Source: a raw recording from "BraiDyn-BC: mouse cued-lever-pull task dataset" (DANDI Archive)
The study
The dataset links activity across the whole dorsal cortex to movement and behavioural change while head-fixed mice learn, over 15 sessions, to pull a lever after a tone for water. The same mice were also imaged at rest and, after training, under anaesthesia with sensory stimulation.

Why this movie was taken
It is an awake resting-state recording from before the first training day, without tones or rewards; the lever could be pulled freely. Female mouse VG1-GC#73 (VGluT1-Cre::Ai162, 112 days old), GCaMP6s in excitatory neurons, wide-field through the intact skull: population activity, not single cells. Olfactory bulbs at top, visual cortex at bottom, left hemisphere on the left. Left panel: blue-excited fluorescence, fixed contrast. Right panel: blue minus violet dF/F against each pixel's 25th percentile in this clip, -4.6% (black) to +40.8% (white); some blood-flow signal remains on vessels. A 59.4 s excerpt; each frame averages 9 raw frames (about 0.3 s). Motion-corrected by the authors; no bleaching correction stated. Scale not recorded. Load-sensor body movement exceeded the session average at about 8-12, 24-30, 42-46 and 54-58 s; lever pull and lick contacts at 54.4-54.9 s. Nobody chose the clip for its content; it may be uneventful.

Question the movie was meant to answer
How does activity across the dorsal cortex vary in an awake resting mouse, and does it relate to spontaneous movement?

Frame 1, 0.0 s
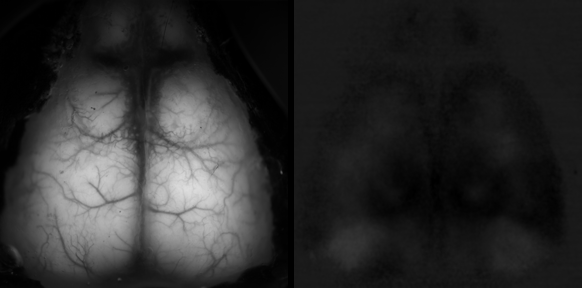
The dorsal cortex of an awake mouse is seen here through intact skull: olfactory bulbs in front, then frontal and motor areas, somatosensory cortex at the middle and sides, retrosplenial cortex along the midline, and visual cortex at the back. Excitatory neurons carry GCaMP6s, which brightens when spiking raises their calcium. Each pixel pools many cell bodies and much neuropil, and the slow indicator smooths fast spiking. Dark branching vessels and the midline sinus mark the blood supply, whose absorption also changes with activity and is only partly removed by the violet subtraction.

Thalamic input, long-range and callosal connections, and arousal-related neuromodulators are known to coordinate these areas even without a task. The recording asks how that ongoing activity varies, and whether it follows spontaneous movement, before any training.

At this moment the cortex is in a low-activity state, outside the listed movement bouts. Most areas sit near or below their own 25th-percentile level, lowest around the midline and in right lateral cortex. Visual cortex is modestly raised on both sides, and a faint paired spot, probably trunk or hindlimb somatosensory cortex, stands out from its quiet surroundings while itself still below reference. These paired features fit shared bilateral drive, although left lateral cortex is higher than right, so the match is incomplete and one frame cannot identify its source.

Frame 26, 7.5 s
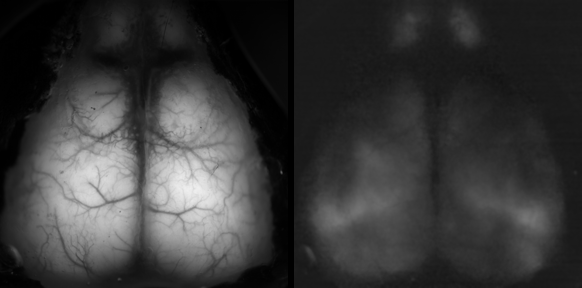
The cortex leaves its low state and passes through alternating posterior and anterior activity patterns, all before the first listed movement bout. Activity first sinks further at 1.2–1.5 s, most deeply around the midline and medial parietal areas. By 3.3–3.6 s the olfactory bulbs rise together with an oblique band between somatosensory and visual cortex, probably posterior parietal and higher visual areas with rear barrel cortex: its lateral end lies within the territory that whisker-pad stimulation drives in this mouse under anaesthesia. Most cortex dips near 4.2 s. At 5.1–6.3 s frontal-motor and lateral somatosensory areas rise while the bulbs and probable trunk-limb cortex are low; visual cortex, mainly on the left, rises with them at first, so the pattern is not purely anterior. The bulb-and-band pattern returns more strongly at 7.5 s, extending further through somatosensory cortex on the left.

The recurrence suggests shared networks, with callosal links or common thalamic and arousal input probably matching the hemispheres. Bulb signals, likely from mitral and tufted cells, which lock to the sniff rhythm in other mouse work (PMC7378796), could reflect sniffing, perhaps coupled to whisking, but neither is measured here. The load sensor averages 0.8 of the session mean over 6–8 s, against 0.2 over 4–6 s, so small body movements may already accompany the 7.5 s rise; preparation or spontaneous cycling also remains possible.

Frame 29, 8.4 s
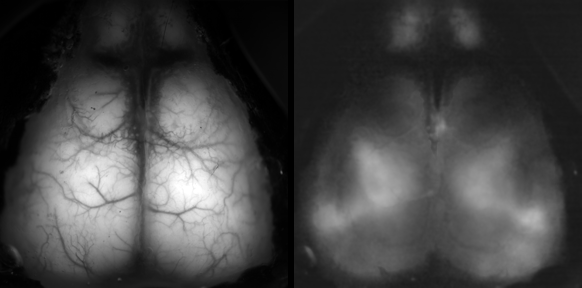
Somatosensory cortex is abruptly recruited on both sides as the first listed movement bout begins. The earlier bulb-and-band pattern still climbs to 7.8 s, most in right posterolateral and visual cortex, and levels off at 8.1 s. Then, within one 0.3 s step, large paired territories flanking the midline, probably trunk and limb somatosensory cortex with adjoining parietal cortex, rise from about 9% to 21% above reference. The posterolateral band and medial frontal strips rise with them, while lateral frontal cortex gains only about 2–3%, so the whole cortex is not equally engaged.

This speed fits synchronous excitatory firing reported by GCaMP6s. Touch and proprioceptive feedback relayed through thalamus probably contribute, alongside motor-related and arousal input; in other cortex-wide imaging, the forelimb and hindlimb somatosensory areas carry most information about whether a mouse is moving or resting (PMC10986998). The weaker climb before the jump could be preparation, but the load sensor had already risen before 8 s, so feedback from small movements is at least as likely. A bright spot beside the anterior sinus appears together with the response. The brain shifts far too little within the image plane to produce it; midline frontal activity, vascular change or slight movement in depth remain possible, so I would not assign it to one source.

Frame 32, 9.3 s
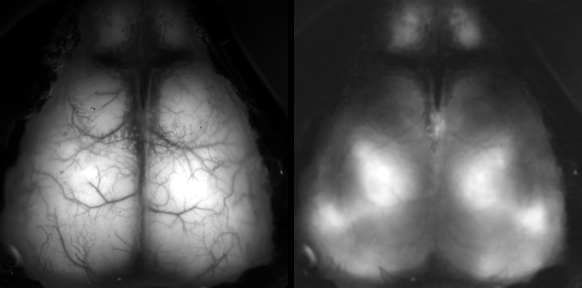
The somatosensory response intensifies and stays focused as the movement bout continues. Probable trunk and limb cortex climbs at every step on both sides, from about 21% above reference at bout onset to 28% at 8.7 s, 31% at 9.0 s and 34% at 9.3 s. This decelerating rise fits continued excitatory firing added to calcium signal that GCaMP6s has not yet lost, approaching a balance between new influx and decay; the 0.3 s averaging cannot resolve individual movements.

The strongest activity remains in the probable trunk and limb territories, with an anterolateral extension that may include forelimb cortex. The posterolateral areas rise almost as high, and rear visual cortex also strengthens, while retrosplenial and lateral frontal cortex rise much less. A purely uniform arousal signal would not predict this body-map-like pattern; sensory feedback from movement fits better, with arousal possibly boosting it. The posterolateral areas overlap whisker-responsive cortex, so whisking during the bout may contribute, though it is not measured. The bright spot beside the anterior sinus strengthens with the rest of the response.

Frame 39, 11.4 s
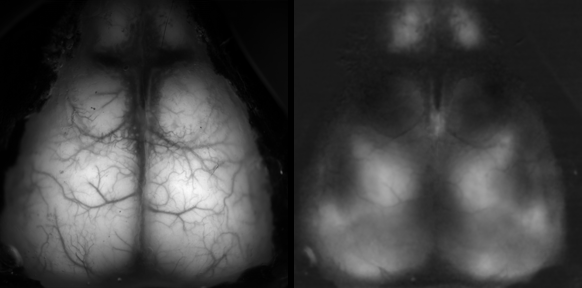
The somatosensory response is sustained, then collapses before the approximate 12 s end of the bout. Left trunk-limb cortex dips slightly by 9.9 s and recovers at 10.2 s, while the right keeps climbing to about 37–38% by 10.5 s, so the two sides are not driven identically. The signal beside the anterior sinus flares briefly at 10.2 s. Probable trunk and limb cortex is still strongly active at 10.8 s, while the posterolateral areas have already weakened, so these territories do not share one time course. Both then fall steeply through 11.4 s, probably because firing has dropped and GCaMP6s is losing calcium, perhaps as sensory feedback wanes; the load sensor averages less over 10–12 s than over 8–10 s.

Retrosplenial and medial parietal cortex lose about half their signal but remain above reference, and lateral frontal cortex returns to about its reference level, while visual cortex and the olfactory bulbs keep most of theirs. This uneven decline argues against arousal simply switching off everywhere. Vessels now stand out darker, so delayed, incompletely corrected blood-volume increase may exaggerate the fall.

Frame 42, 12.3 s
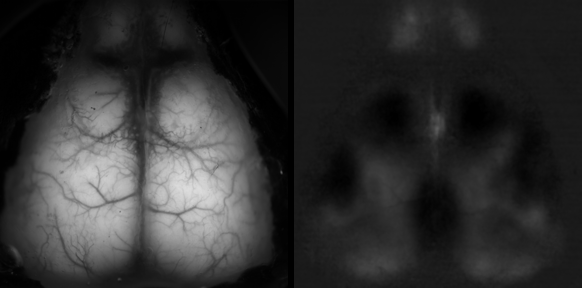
The cortex returns to a widespread low state as the movement bout ends. The decline pauses first: at 11.7 s the probable trunk and limb territories lose little and the right posterolateral area holds, while the olfactory bulbs and medial frontal strips rise slightly; visual cortex keeps falling. All of these then fall through 12.0 s and nearly go quiet by 12.3 s, in both hemispheres. This second drop, from about 19% to 4% in trunk-limb cortex, straddles the approximate 12 s mark and is as large as the one that came before the pause.

The bulbs and visual cortex now fade too, so a late, shared loss of arousal-related drive becomes more plausible alongside waning sensory feedback. GCaMP6s's slow decay means firing probably fell before the signal did. Lateral frontal, lateral somatosensory and retrosplenial-medial parietal areas drop below their reference level; reduced firing or uncorrected blood volume could explain this. The bright spot beside the anterior sinus outlasts the bout, which favours a slow vascular component or persistent midline activity.

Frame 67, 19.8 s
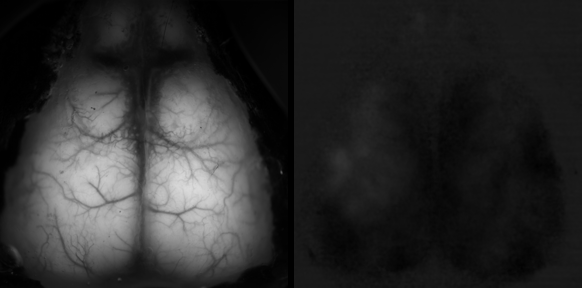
Without listed body movement, the cortex settles back into changing posterior and anterior patterns. The olfactory bulbs sink below reference at 13.5 s while visual cortex, after fading, brightens again mainly on the right. By 14.7 s the bulbs, posterolateral band and visual cortex rise within a broader, mostly bilateral activation, after a frontal rise at 14.1 s. This fades by 16.2 s, and at 17.4 s frontal-motor and lateral somatosensory areas, probably including whisker or face cortex, are active while the bulbs are low again.

The 14.7 s activation falls in a period when the load sensor averages 0.7 of the session mean, against 0.2–0.3 just before and after, so the bulb-and-band pattern may accompany small body movements, much as the 7.5 s rise may have done. The frontal-lateral pattern at 17.4 s comes with a low reading and is a better candidate for spontaneous activity, although whisking or small facial movements could drive it undetected. All patterns are much weaker than the bout response.

By 19.8 s excitatory activity is low nearly everywhere, with a faint residue in left lateral somatosensory cortex, so the hemispheres are not rigidly locked. The bright spot beside the anterior sinus outlasts the bout and is gone by 15.3 s, consistent with a slow vascular component.

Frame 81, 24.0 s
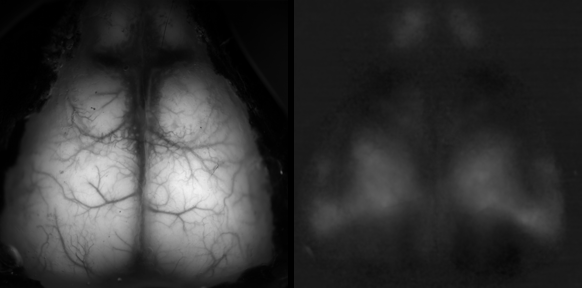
Before the second listed bout, excitatory activity passes from the frontal-lateral pattern to trunk-limb cortex with the posterolateral band and bulbs. Frontal-motor cortex rises at 20.4 s, more on the right, and lateral somatosensory cortex joins on both sides from 20.7 s, while the olfactory bulbs are low. This fades by 21.9 s, lingering in left lateral somatosensory cortex, and frontal and lateral areas fall well below reference at 22.5 s.

Probable trunk and limb somatosensory cortex then brightens by 23.4 s, at first more on the left, and strengthens on both sides by 24.0 s as the bulbs and posterolateral band join clearly. Right visual cortex stays low, so the recruitment is selective.

The territories resemble those of the first bout, but the response is weaker and builds before the approximate 24 s mark. The load sensor averages 0.5 over 22–24 s, still below the session average but above the 0.2 of the preceding quiet, so small movements probably already send sensory feedback. Preparation, rising arousal or spontaneous cycling could contribute, but the build-up cannot be read as purely premovement.

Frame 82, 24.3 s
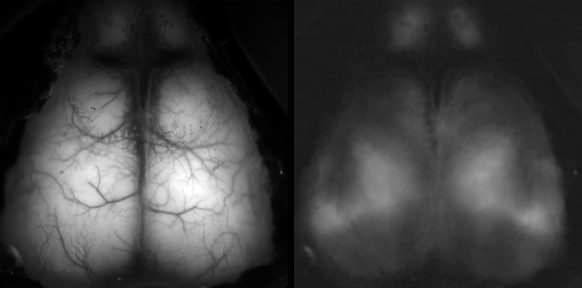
The second listed bout begins with a sharp, bilateral jump in excitatory activity on top of the earlier build-up. Within 0.3 s, probable trunk and limb somatosensory cortex doubles, from about 9% to 18% above reference, and the posterolateral band and olfactory bulbs brighten strongly too. Lateral frontal cortex also rises, by about 4–5% against 2–3% at the first bout's onset, as do retrosplenial and visual cortex, including the right visual area that was low at 24.0 s; all of these remain much weaker.

A body-map-like response on a broad lift fits sensory feedback and motor-related input combined with arousal-linked drive. In other awake mice, cholinergic and noradrenergic axons across dorsal cortex track arousal and movement bouts (PMC10238096), though neither is measured here. The abrupt step after a gradual rise suggests that movement added new drive to an already active network, but the approximate bout time cannot prove that order.

The anterior sinus stays nearly unchanged and so stands out dark between brightening medial frontal strips, which shows that the lift belongs to cortex rather than to a change in illumination.

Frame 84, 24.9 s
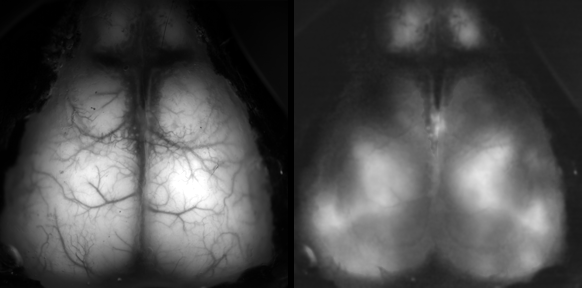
The second bout's response grows and spreads backward, with visual cortex now recruited behind the somatosensory areas. Probable trunk and limb cortex gains most by 24.6 s, more on the right, and rises further by 24.9 s. Visual cortex, faint at 24.3 s, climbs through both steps from about 5% to 18% above reference, most in its rear and lateral parts, while the olfactory bulbs strengthen again and retrosplenial cortex stays comparatively weak.

This lag fits rapid sensory and motor-related drive followed by a broader state change. In other mouse work, running first depolarises primary visual cortex and then hyperpolarises it, whereas barrel cortex and a secondary visual area are only hyperpolarised (PMC5883328), so a state-related visual rise is plausible but arousal does not simply excite every area. Visual input from the mouse's own movements could add to it. Left lateral frontal cortex eases by 24.9 s, so the lift is no longer shared everywhere.

The spot beside the anterior sinus brightens over the same steps and follows the general response, again without enough in-plane movement to account for it.

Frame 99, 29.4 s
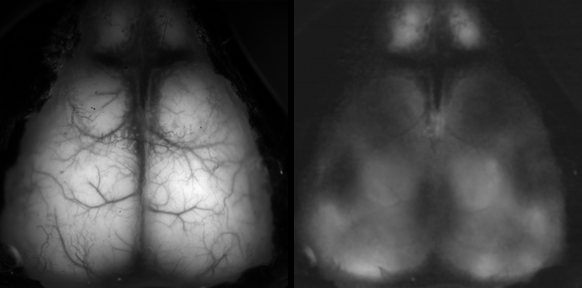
The somatosensory response peaks and then collapses while the second listed bout is still under way. Probable trunk and limb cortex climbs to its strongest level at 26.4–27.0 s, near the top of the display range, and the advantage shifts from the right hemisphere to the left. Different limbs or postures could feed each side differently, though none is measured. Visual cortex and the right posterolateral area crest near 25.8 s, whereas the bulbs and medial frontal strips peak at 27.3 s, so these areas do not follow one common time course.

Activity in trunk and limb cortex drops steeply by 27.9 s and keeps falling through 29.4 s, before the approximate 30 s end. The load sensor's mean also falls, from 4.4 over 26–28 s to 1.7 over 28–30 s, so weaker movement is a likely cause, with adaptation, reduced motor-related gating and GCaMP6s decay shaping the fall. At 28.8 s visual, frontal and bulb activity briefly recovers while trunk-limb cortex hardly gains, then resumes falling. By 29.4 s retrosplenial and medial parietal cortex are weaker than their neighbours but still above reference. The bulbs and rear visual cortex outlast the somatosensory peak, as in the first bout, perhaps through sustained arousal or sniffing.

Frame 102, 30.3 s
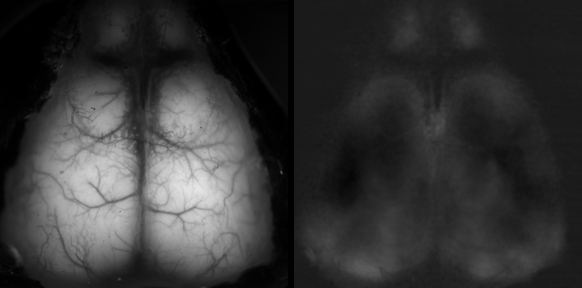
The cortex drops into a widespread low state as the second listed bout ends, much as it did after the first. Probable trunk and limb cortex fades at each step and is nearly indistinguishable by 30.3 s, with the right side lasting slightly longer. Visual and posterolateral areas dim strongly too, leaving a weak residue mainly in rear visual cortex. The olfactory bulbs start from a higher relative level but fall in step, losing about a quarter to a third of their signal at each of the first steps. This shared loss fits waning body feedback together with reduced arousal or sniffing, although GCaMP6s decay hides exactly when firing fell. Lateral somatosensory cortex lies below reference on the left, where lower firing and residual blood volume both remain possible.

By 30.3 s, an anterior-lateral frontal rim rises on both sides while the bulbs continue to fade. This opposite change cannot be passive decay everywhere; it may be the frontal part of the earlier frontal-lateral pattern re-emerging, though lateral somatosensory cortex has not joined and one step cannot establish that.

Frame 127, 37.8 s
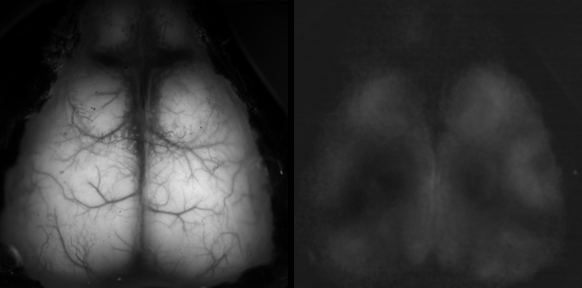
Excitatory activity returns to frontal-lateral and bulb patterns after the second bout, with no listed body movement. The frontal rim of 30.3 s vanishes at 30.6 s, then frontal-motor cortex jumps back at 30.9 s and by 31.5 s is active on both sides with lateral somatosensory cortex, probably whisker or face territory, while the olfactory bulbs are low. It persists to about 33.3 s, with left lateral somatosensory cortex strong again at 33.0 s. By 34.2–34.8 s the bulbs are bright over a diffuse lift strongest in visual and retrosplenial cortex, and the posterolateral band is only faint, so bulb and band need not scale together.

At 35.4 s most cortex is low, except for the bulbs and right lateral somatosensory cortex; the earlier residue was on the left, so neither hemisphere consistently lags. Frontal-lateral activity returns by 35.7 s, wanes and rebuilds, and is stronger on the right at 37.8 s, as the bulbs fade. The load sensor stays at 0.2–0.3 throughout, so gross body movement does not explain these patterns; intrinsic network activity could, although whisking, facial movement or sniffing could drive them unseen.

Retrosplenial cortex brightens modestly by 37.8 s. The narrow midline streak that preceded it is more likely residual sinus blood signal.

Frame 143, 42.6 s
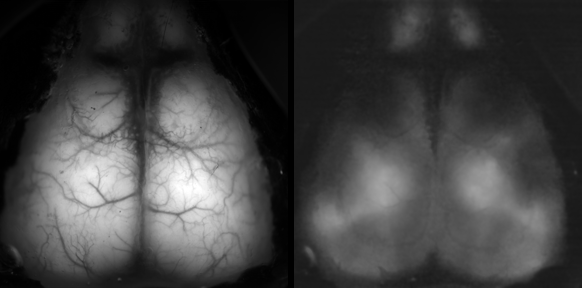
The third listed bout recruits excitatory neurons in the body-map territories from a nearly quiet cortex. Frontal-motor and lateral somatosensory activity, stronger on the right, persists at 38.7–39.0 s, then fades by 39.3 s, with only weak brief returns through 41.1 s. Retrosplenial cortex dips at 38.7–39.6 s, then recovers as a wedge wider than the sinus, so probably partly neural.

Between 41.7 and 42.6 s, spanning the approximate 42 s mark, probable trunk and limb cortex, the posterolateral areas and the olfactory bulbs brighten strongly on both sides. Visual and retrosplenial cortex rise more weakly and lateral frontal cortex least. This third repeat strengthens the link with movement: sensory feedback and motor-related input probably drive the peaks over a broader arousal-related lift. Retrosplenial cortex, the posterolateral areas (more on the right) and the bulbs lead: by 42.0 s they stand at about 6%, 5–8% and 3%, while trunk-limb cortex has reached only 3%. The long trunk-limb build-up before the second bout is therefore not a consistent precursor, but some posterior and midline areas do rise just before the jump, through arousal, preparation or first small movements. The anterior sinus stays dark between brightening medial frontal strips because it changes little itself.

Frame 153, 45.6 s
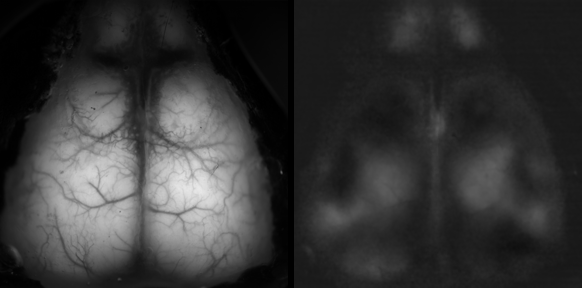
The third bout's body-map response peaks, shifts within the right hemisphere, then collapses before the approximate 46 s end, as in the earlier bouts. Excitatory activity in probable trunk and limb cortex climbs through 43.2 s and peaks at 44.4 s, at about 31% above reference on the left and 35% on the right, while outer frontal cortex returns to about its reference level. By 44.7 s the left side is easing, but the right stays strong and its anterolateral part, probably forelimb cortex, holds at about 24% as the left falls to 15%. This one-sided change fits a movement phase loading the left forelimb more, relayed through crossed pathways, though no limb was tracked.

Everything dims by 45.0 s and falls steeply through 45.6 s, too widely for forelimb feedback alone to explain. The load sensor's mean declines from 2.5 over 42–44 s to 1.6 over 44–46 s, so weaker movement with reduced arousal probably contributes. Part of right visual cortex is now at or below reference while somatosensory cortex is still raised, so visual cortex does not always outlast the body-map response. The spot beside the anterior sinus brightens as the response develops, as in the earlier bouts.

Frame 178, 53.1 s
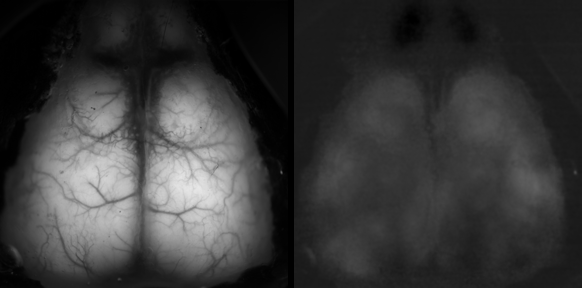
Between the third and fourth listed bouts, excitatory activity swings through a broad brief activation, a deep posterior low and a second anterior-lateral rise. By 46.8 s the body-map response is gone, the olfactory bulbs are below reference and a frontal rim is active on both sides, as after the second bout. This grows by 47.4 s into a broad bilateral activation of about 8–11% above reference in frontal, lateral and trunk-limb cortex, while the bulbs stay low and visual cortex is only faintly raised; it fades by 48.0 s as the bulbs return. The load sensor reads only 0.2, so trunk-limb cortex can be moderately active without strong body movement. Visual, parietal and medial somatosensory cortex sink together from 48.6 to 49.2 s and rebound at 49.8 s; reduced shared drive is likely, though a brief uncorrected blood-volume change could deepen the dip.

Frontal-lateral cortex is active again by 51.6 s, more strongly on the right in front, while the bulbs are faintly raised, so the two do not always oppose each other. Left visual and retrosplenial cortex join by 53.1 s, and the bulbs fall far below reference. This precedes the lever contact at about 54.4 s, so preparation or unmeasured whisking is possible, but a similar pattern at 37.8 s faded before the third bout.

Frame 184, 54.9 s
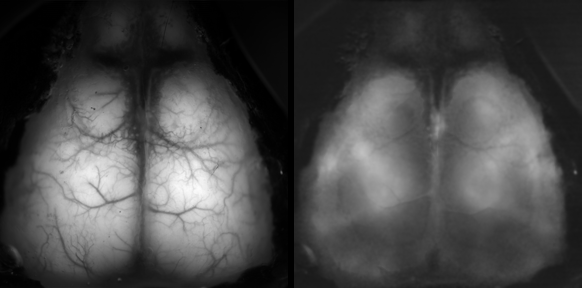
Excitatory activity stays raised in frontal-lateral cortex, then jumps across motor and somatosensory cortex as the mouse contacts the lever and licks. Lateral somatosensory cortex, probably whisker or face territory, peaks at 53.4 s on both sides, more on the right. It eases by 54.3 s, but frontal, lateral and trunk-limb areas still stand about 6–8% above reference, while the bulbs remain below it. Frontal cortex thus stays active from 53.1 s until the action, a longer hold at that level than in any earlier quiet period. In other mice, cortex-wide activity predicts self-initiated lever pulls seconds ahead (PMC9671502), so preparation is plausible, although similar frontal peaks occurred earlier without an action and this is one event.

By 54.6 s, probable trunk and limb cortex and lateral frontal-motor cortex surge together, and the olfactory bulbs recover from their low. At 54.9 s the response strengthens, especially along a left band reaching probable forelimb cortex. Earlier bouts left lateral frontal cortex weak; at about 19% its recruitment here fits forelimb and orofacial motor commands plus touch feedback, although the pulling limb is not given. Visual cortex lags, so arousal alone is insufficient. A midline line brightens along the sinus, with too little in-plane movement to account for it.

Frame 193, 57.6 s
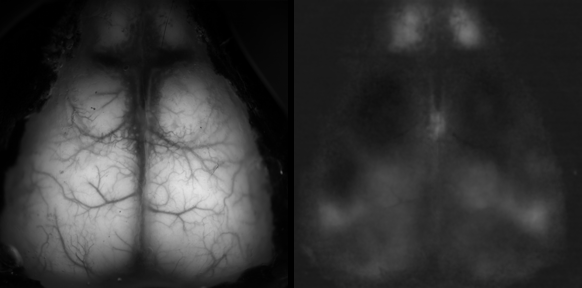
The action-related response narrows from frontal and probable forelimb territories to a compact pair in probable trunk and hindlimb cortex, then collapses before the approximate 58 s end, as in earlier bouts. Lateral frontal cortex and the left band reaching forelimb cortex crest by 55.2 s, just after lever and lick contact ends, and lose more than a third of their signal by 55.8 s, while trunk-hindlimb cortex stays near its 55.5 s peak on both sides. Excitatory drive has probably shifted from forelimb and orofacial action to postural or hindlimb feedback, with GCaMP6s blurring the timing.

The olfactory bulbs brighten strongly from 55.8 to 56.4 s, and the posterolateral areas sharpen as frontal cortex dims. Trunk-hindlimb activity falls steeply by 57.6 s, yet bulbs and posterolateral areas remain raised, perhaps supported by sniffing and whisking. The load sensor averages 2.7 over 56–58 s, more than over 54–56 s, so sensor-measured movement and trunk-limb activity need not decline together, although the 2 s averages hide when movement stopped. Frontal and left lateral somatosensory cortex fall to about their reference level. The frontal surge's brevity supports its link to the action, though this is one event.

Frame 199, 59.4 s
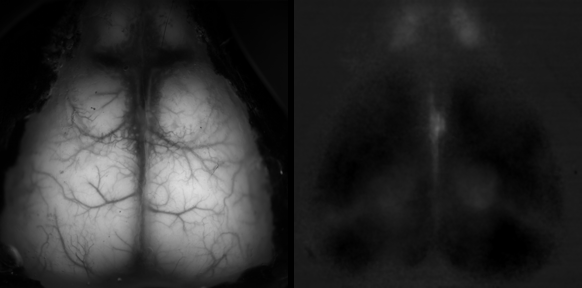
The cortex sinks into a widespread low state as the fourth bout ends, but one brief reactivation interrupts the fall. Trunk-hindlimb, posterolateral and visual signals fade through 58.2 s, along with the olfactory bulbs, so the posterior support seen at 57.6 s was short-lived. At 58.5 s most of the cortex lifts within 0.3 s, including frontal and lateral areas. By 58.8 s the frontal-lateral part is waning while paired trunk-hindlimb cortex sharpens and the bulbs rise further. The load sensor averages 0.7 over 58–60 s, above the 0.2 of quiet periods, so a small late postural movement fits, but spontaneous drive cannot be excluded.

By 59.4 s only the bulbs remain clearly raised; right trunk-hindlimb cortex is near reference and stands out only against its depressed surroundings. Frontal, lateral and visual areas are below reference, visual cortex most deeply on the right. Withdrawn shared drive probably lowers firing, and delayed blood-volume increase may deepen the dip. The lengthening midline streak follows the sinus and is probably vascular.

Across the clip, every listed bout recruits the body map most strongly, and some weaker bulb and posterolateral rises come with smaller load-sensor increases, whereas frontal-lateral patterns also occur in sensor quiet; the recording shows association, not cause.

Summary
Excitatory neurons across the mouse dorsal cortex share thalamic, callosal and neuromodulatory input, and their GCaMP6s signal reports pooled, slowed firing. Here the cortex moved between three broad states. Outside the listed bouts it showed frontal-lateral activity (about 5–6, 17, 20–21, 31–33, 36–39 and 51–54 s) or olfactory bulb activity, often with a posterolateral band (3.6, 7.5, 14.7 and 34.2–34.8 s), and one broad activation that also reached trunk-limb cortex (47.4 s).

Each listed movement bout (about 8–12, 24–30, 42–46 and 54–58 s) strongly recruited paired territories, probably trunk and limb somatosensory cortex, with posterolateral areas, probably including rear whisker cortex, and the bulbs. Sensory feedback, motor-related input and arousal probably combined to drive this. Activity then collapsed, beginning before each bout's approximate end, into widespread low states (12.3, 30.3 and 59.4 s) that residual blood signal may deepen. Lever and lick contact at 54.4–54.9 s was accompanied by an added lateral frontal-motor and probable forelimb surge, cresting near 55.2 s and fading before trunk-hindlimb activity.

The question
The movie answers partly. Activity varies as structured, mostly bilateral patterns, and the largest responses coincide with all four listed movement bouts. Over 2 s averages, trunk-limb activity follows the load sensor closely (correlation 0.94) and the bulbs nearly so (0.85), but lateral frontal activity only weakly (0.35). The same regional contrast appears in this mouse after training and in two other mice. Uniform arousal alone is therefore insufficient.

The sensor also rose slightly outside the bouts (6–8, 14–16 and 22–24 s), together with bulb, posterolateral or trunk-limb activity, so some apparently spontaneous rises may accompany small movements. Frontal-lateral activity (17.4, 37.8 and 53.1 s) occurs with low readings, so body movement does not explain all variation. Four approximate bouts in one mouse, with no whisker, face, pupil or limb tracking here, show association but cannot separate movement commands, feedback and arousal or establish cause.

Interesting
First, frontal and bulb activity seem to be related differently to movement: among low-movement periods, bulb and posterolateral activity tends to rise with the load sensor and frontal activity to fall. Frontal peaks sometimes coincide with bulb lows, but a strict alternation is not established: their correlation is weak (about −0.2), little beyond chance, and both were raised at 51.9 s. Confidence is low to moderate, because the movement relation rests on 21 rounded 2 s averages and the frontal part did not recur in this mouse's later recording. Longer recordings with respiration, whisker and pupil tracking, then bulb or whisker-pad silencing, would test this.

Second, trunk-limb activity falls steeply before the bouts end (11.1–11.4, 27.6–29.4, 45.0–45.6 and 56.4–57.6 s). Weaker movement is a good candidate in the first three, since the sensor mean also declines, but in the fourth the 56–58 s mean is higher than before. Adaptation or a late hyperpolarisation, as seen in limb cortex during running (PMC5883328), could add to it. Confidence is moderate, given 2 s sensor averages. Aligning activity to the raw load-sensor trace and limb video, and comparing passive limb movement, would help.

Third, visual cortex behaves inconsistently: it lags somatosensory cortex at 24.3–24.9 s and outlasts it in the second bout, yet part of its right side drops below reference at 45.6 and 59.4 s. State-dependent drive, which in other mice first excites and then suppresses primary visual cortex (PMC5883328), visual input or blood volume could contribute. Confidence in the cause is low; darkness, pupil tracking and calcium-independent haemodynamic controls would separate them.

